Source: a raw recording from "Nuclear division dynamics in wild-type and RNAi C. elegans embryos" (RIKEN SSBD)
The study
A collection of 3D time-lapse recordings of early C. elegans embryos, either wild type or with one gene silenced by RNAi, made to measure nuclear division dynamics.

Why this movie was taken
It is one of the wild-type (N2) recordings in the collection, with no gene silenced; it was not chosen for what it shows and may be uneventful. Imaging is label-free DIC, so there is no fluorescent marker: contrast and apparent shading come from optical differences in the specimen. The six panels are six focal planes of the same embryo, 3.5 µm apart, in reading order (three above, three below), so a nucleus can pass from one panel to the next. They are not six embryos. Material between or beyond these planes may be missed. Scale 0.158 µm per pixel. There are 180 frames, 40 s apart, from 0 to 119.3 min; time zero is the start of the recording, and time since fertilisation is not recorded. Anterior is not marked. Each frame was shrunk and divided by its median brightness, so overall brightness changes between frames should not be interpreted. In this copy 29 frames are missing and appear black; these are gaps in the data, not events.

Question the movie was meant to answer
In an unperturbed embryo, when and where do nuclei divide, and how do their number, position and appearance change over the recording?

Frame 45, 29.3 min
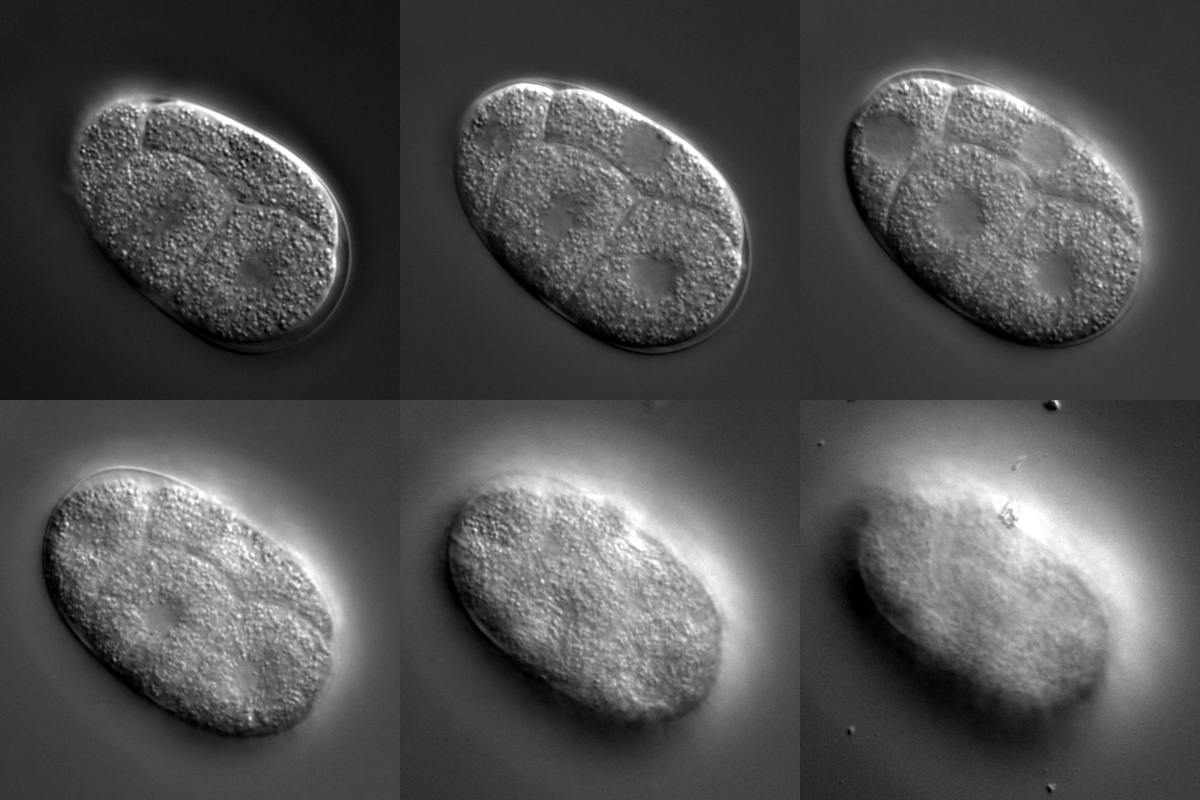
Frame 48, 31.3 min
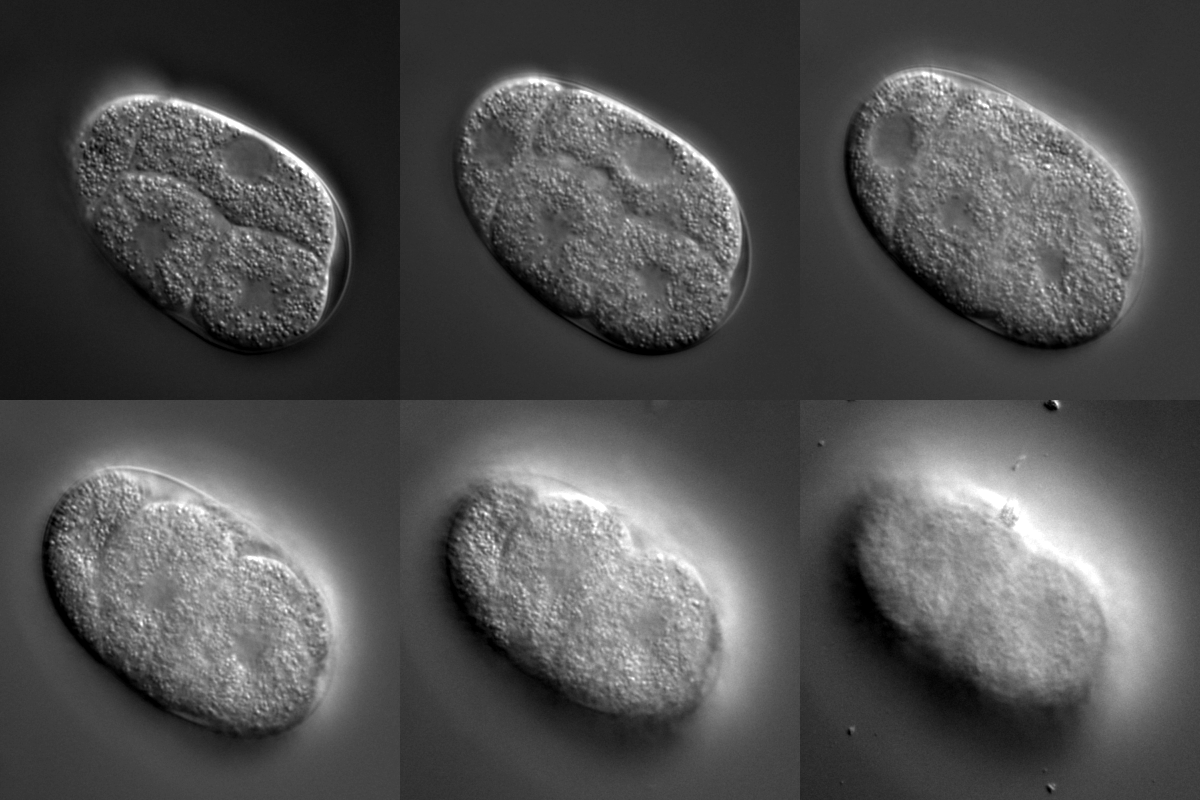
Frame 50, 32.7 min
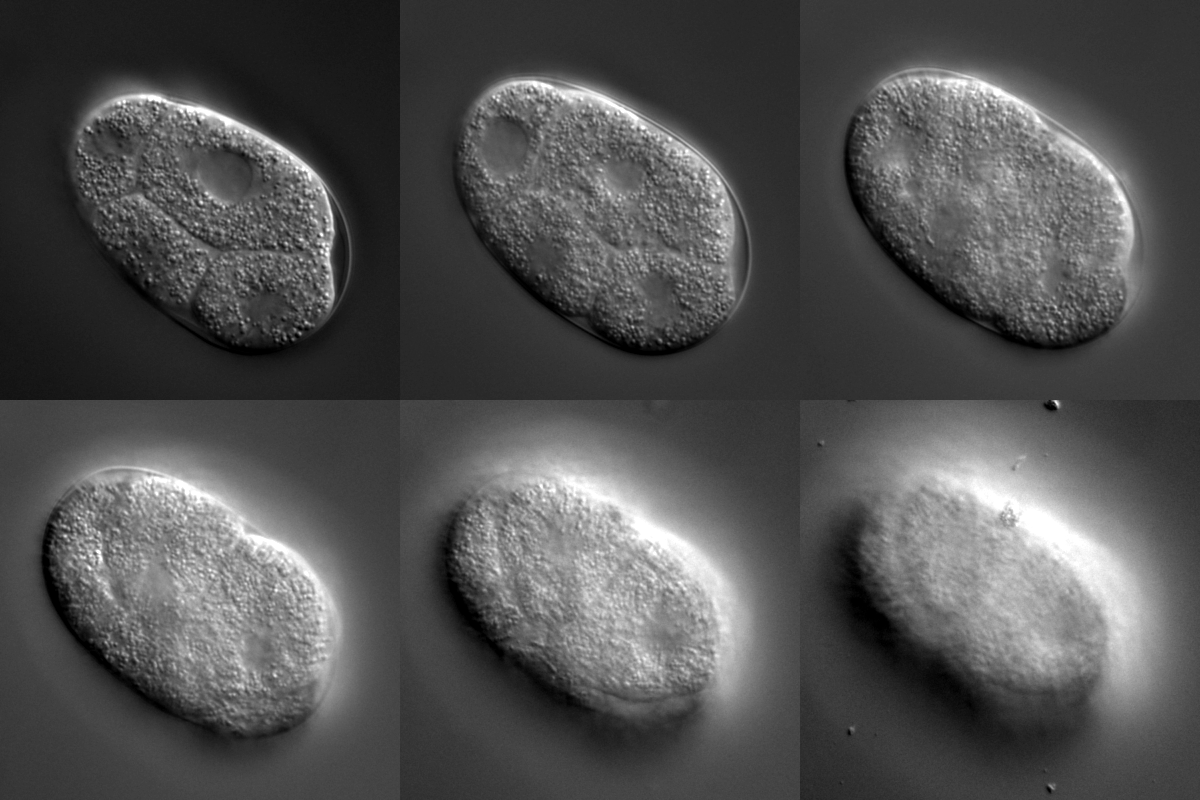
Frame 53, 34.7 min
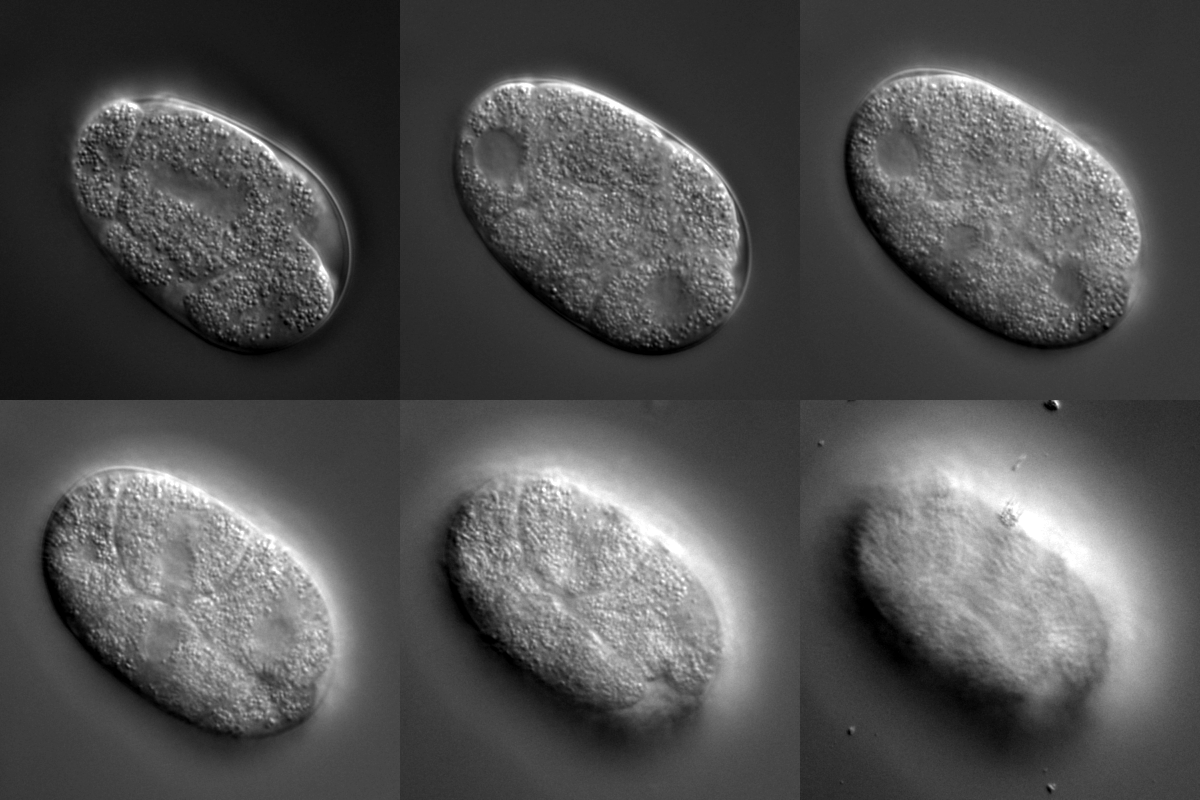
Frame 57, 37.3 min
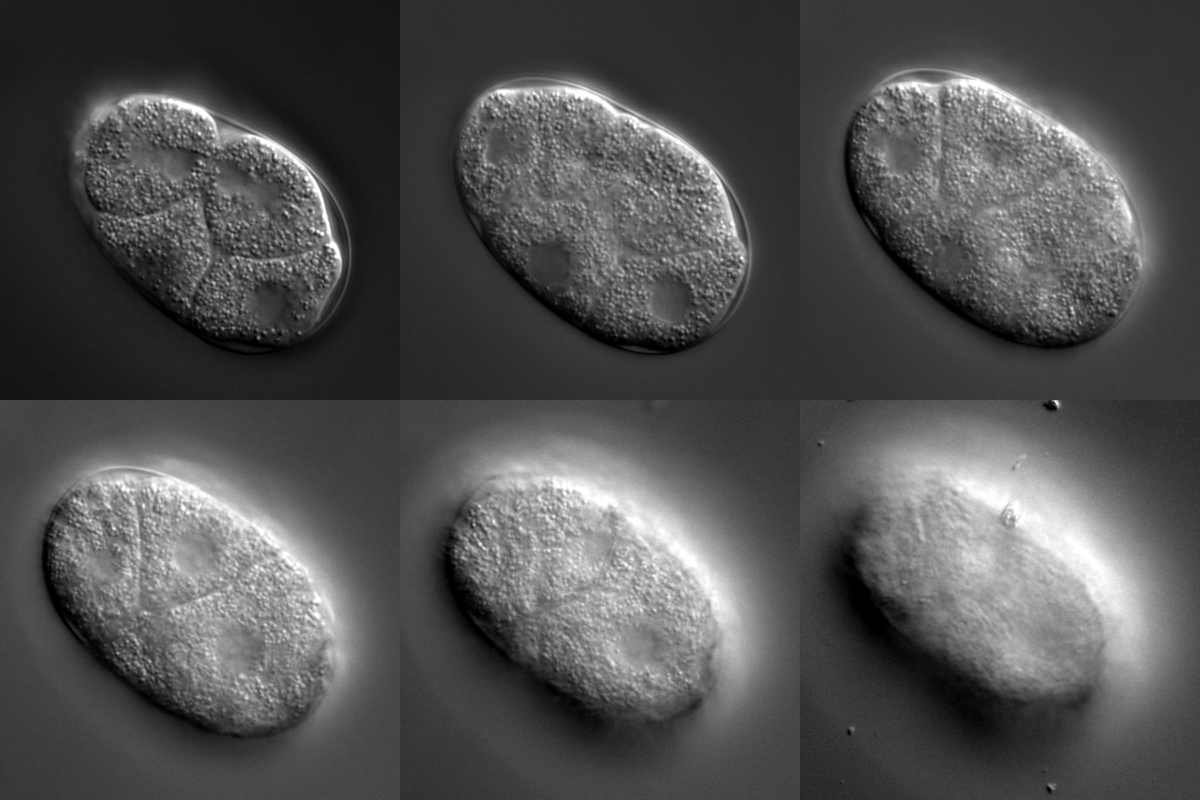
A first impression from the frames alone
The embryo rolls about its long axis while ABa and ABp divide, with the two P1 daughters shifting in sequence. Seen: the EMS nucleus moves from the third plane toward the first within about 40 s near 31 min. P2's nucleus follows later and by less, while ABa and ABp bulge in the deeper planes. A rigid roll would move both ends together, so the delay suggests a twist travelling along the embryo or separate cell movements. Known: dividing AB cells have chiral cortical flows, and the eggshell limits spindle elongation. Which of these drives the roll is inference. The onset comes before any visible furrow, so furrow ingression is an unlikely trigger.

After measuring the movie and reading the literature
Worm embryo cells roll sideways at four-cell division
As the two front cells of a four-cell worm embryo divide, the cells roll about the embryo's long axis inside a shell that stays still; the lower-side nucleus shifts depth at this time in four of four wild-type recordings, and rolls of this kind have been described before.

Two limits come first. The decisive tests (myosin, embryo thickness, AB axes in the siblings, RNAi movies) were not or could not be run, and one sibling, wt_N2_030221_03, shows the nucleus changing depth without nearing the axis, which a plain roll does not predict.

In the main movie the four-cell embryo lies on its side. As ABa and ABp divide, the EMS nucleus, steady until then, rises 3.3-3.9 µm in 40 s (frames 47 to 48) and moves from 11 to 4 µm off the long axis by frame 51, about 46 degrees of turn about an assumed mid-plane axis. AB cells fill the deep ventral side it left. Debris in the field stays within 0.15 pixel at steady sharpness. The cells turn while the mount does not. The turn partly reverses by frame 57. Single focal planes were used, so projection cannot have made the shift; plane spacing limits its precision.

The claimed posterior delay is unresolved. P2 begins to rise in the same interval, but its earlier wandering leaves room for a lag of up to two frames. Among siblings, one shows P2 moving in the same frames as EMS and opposite in depth, one shows no lasting P2 depth change, and one is too weakly tracked but hints at later movement. The motion is not perfectly rigid: here P2 rises with EMS from the other side of the axis. Readings of the AB axes conflict early on; late, ABa swings back while ABp stays flat, in one embryo, and known AB skew could explain that.

An EMS depth shift at AB division is seen in 4 of 4 wild-type movies, and approach to the axis in 3 of 4. The sense of roll is one way in one embryo and the other way in three, which argues against a fixed handed driver without excluding a bias.

Cause is inferred. AB division forces in a confining shell fit best (65%). Ring torque, shown in print at the two-cell stage, is one untested form of this, and the steep final ABa axis does not meet its prediction of long-axis alignment. A chiral driver (20%) and a travelling twist (10%) remain possible.

The phenomenon is not new. Naganathan and colleagues report DV-LR skew at the four-cell stage and removed videos with marked whole-body rotation in that plane, the stage of those videos being inferred. The dataset record does not mention rolling. What is added is frame-by-frame numbers for one embryo.

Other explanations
(1) Drift, focus step or turning mount: excluded in the main movie; not measured in the siblings.
(2) EMS nucleus migrating inside a still cell: against in the main movie, cell borders move too; about 5%, and still possible for 030221_03, where EMS does not near the axis.
(3) Chiral AB cortical flow as main driver: such flows and AB skew are real (PMC4269833). A 1-versus-3 split of roll sense argues against a fixed sense but four embryos cannot exclude a bias, one of the three is weak, and equal mirroring of all movies is assumed; about 20%.
(4) Spindle elongation against slide and coverslip without ring torque: fits the timing, not separable here; within the 65%.
(5) Travelling twist or sequential P1 daughters: about 10%. For: P2 could lag 0-2 frames here and seems later in 030218_04 (weak scores). Against: same frames in 030214_04.

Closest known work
Nearest: PMC4269833 (Naganathan 2014, passages opened). Methods drop one non-RNAi, one ect-2 and two rga-3 RNAi videos with 'a marked whole body rotation along the DV-LR plane'; that these are four-cell videos is inferred from the neighbouring text. It states outright about 20 degrees of skew in the DV-LR plane at the four-cell stage. Differs: the whole-body roll is not measured in the passages read.
PMC11194556 (Middelkoop 2024, passages opened): whole-embryo rotation in the shell at AB cytokinesis, myosin-dependent. Same plane and confinement; differs: two-cell stage.
PMC7394549 (Pimpale 2020, passages opened): chiral flows, AB skews, compression by agarose-pad mounts.
PMC6803361 (Singh 2019, passages opened): rotational cortical flow in compressed embryos at first division; cites whole-embryo rotation.
PMC9148568 (passages opened): shell geometry and four-cell arrangement, no roll at AB division in the passages read.
Left as new: only frame-by-frame numbers for one embryo.

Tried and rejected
First nuclear tracker was captured by smooth background outside the embryo (discarded); replaced with an elliptical mask. After about frame 52 the broad EMS average in a check mixes in AB daughters in planes 4-5, so a check restricts it to planes next to the best one; the sibling tracks still use the broad average, so their later frames are not relied on. Automated AB axes fail the control at frames 44-45 and disagree with the hand-read points at 47-49. P2's angle about the axis was rejected because P2 lies too close to it. Embryo thickness not measurable. Three searches returned nothing useful.
My earlier draft said P2 was not cleanly trackable in two siblings; in 030221_03 it was, and showed no lasting depth change. That draft also left out the ABa readings at frames 52-53 and the partial reversal.
Artefact check: panels are single focal planes, not projections; scaling by median brightness cannot move a nucleus between planes, and frames 47 and 48 are both present. Depth is sampled every 3.5 µm, which limits size and angle but not the existence of the shift.

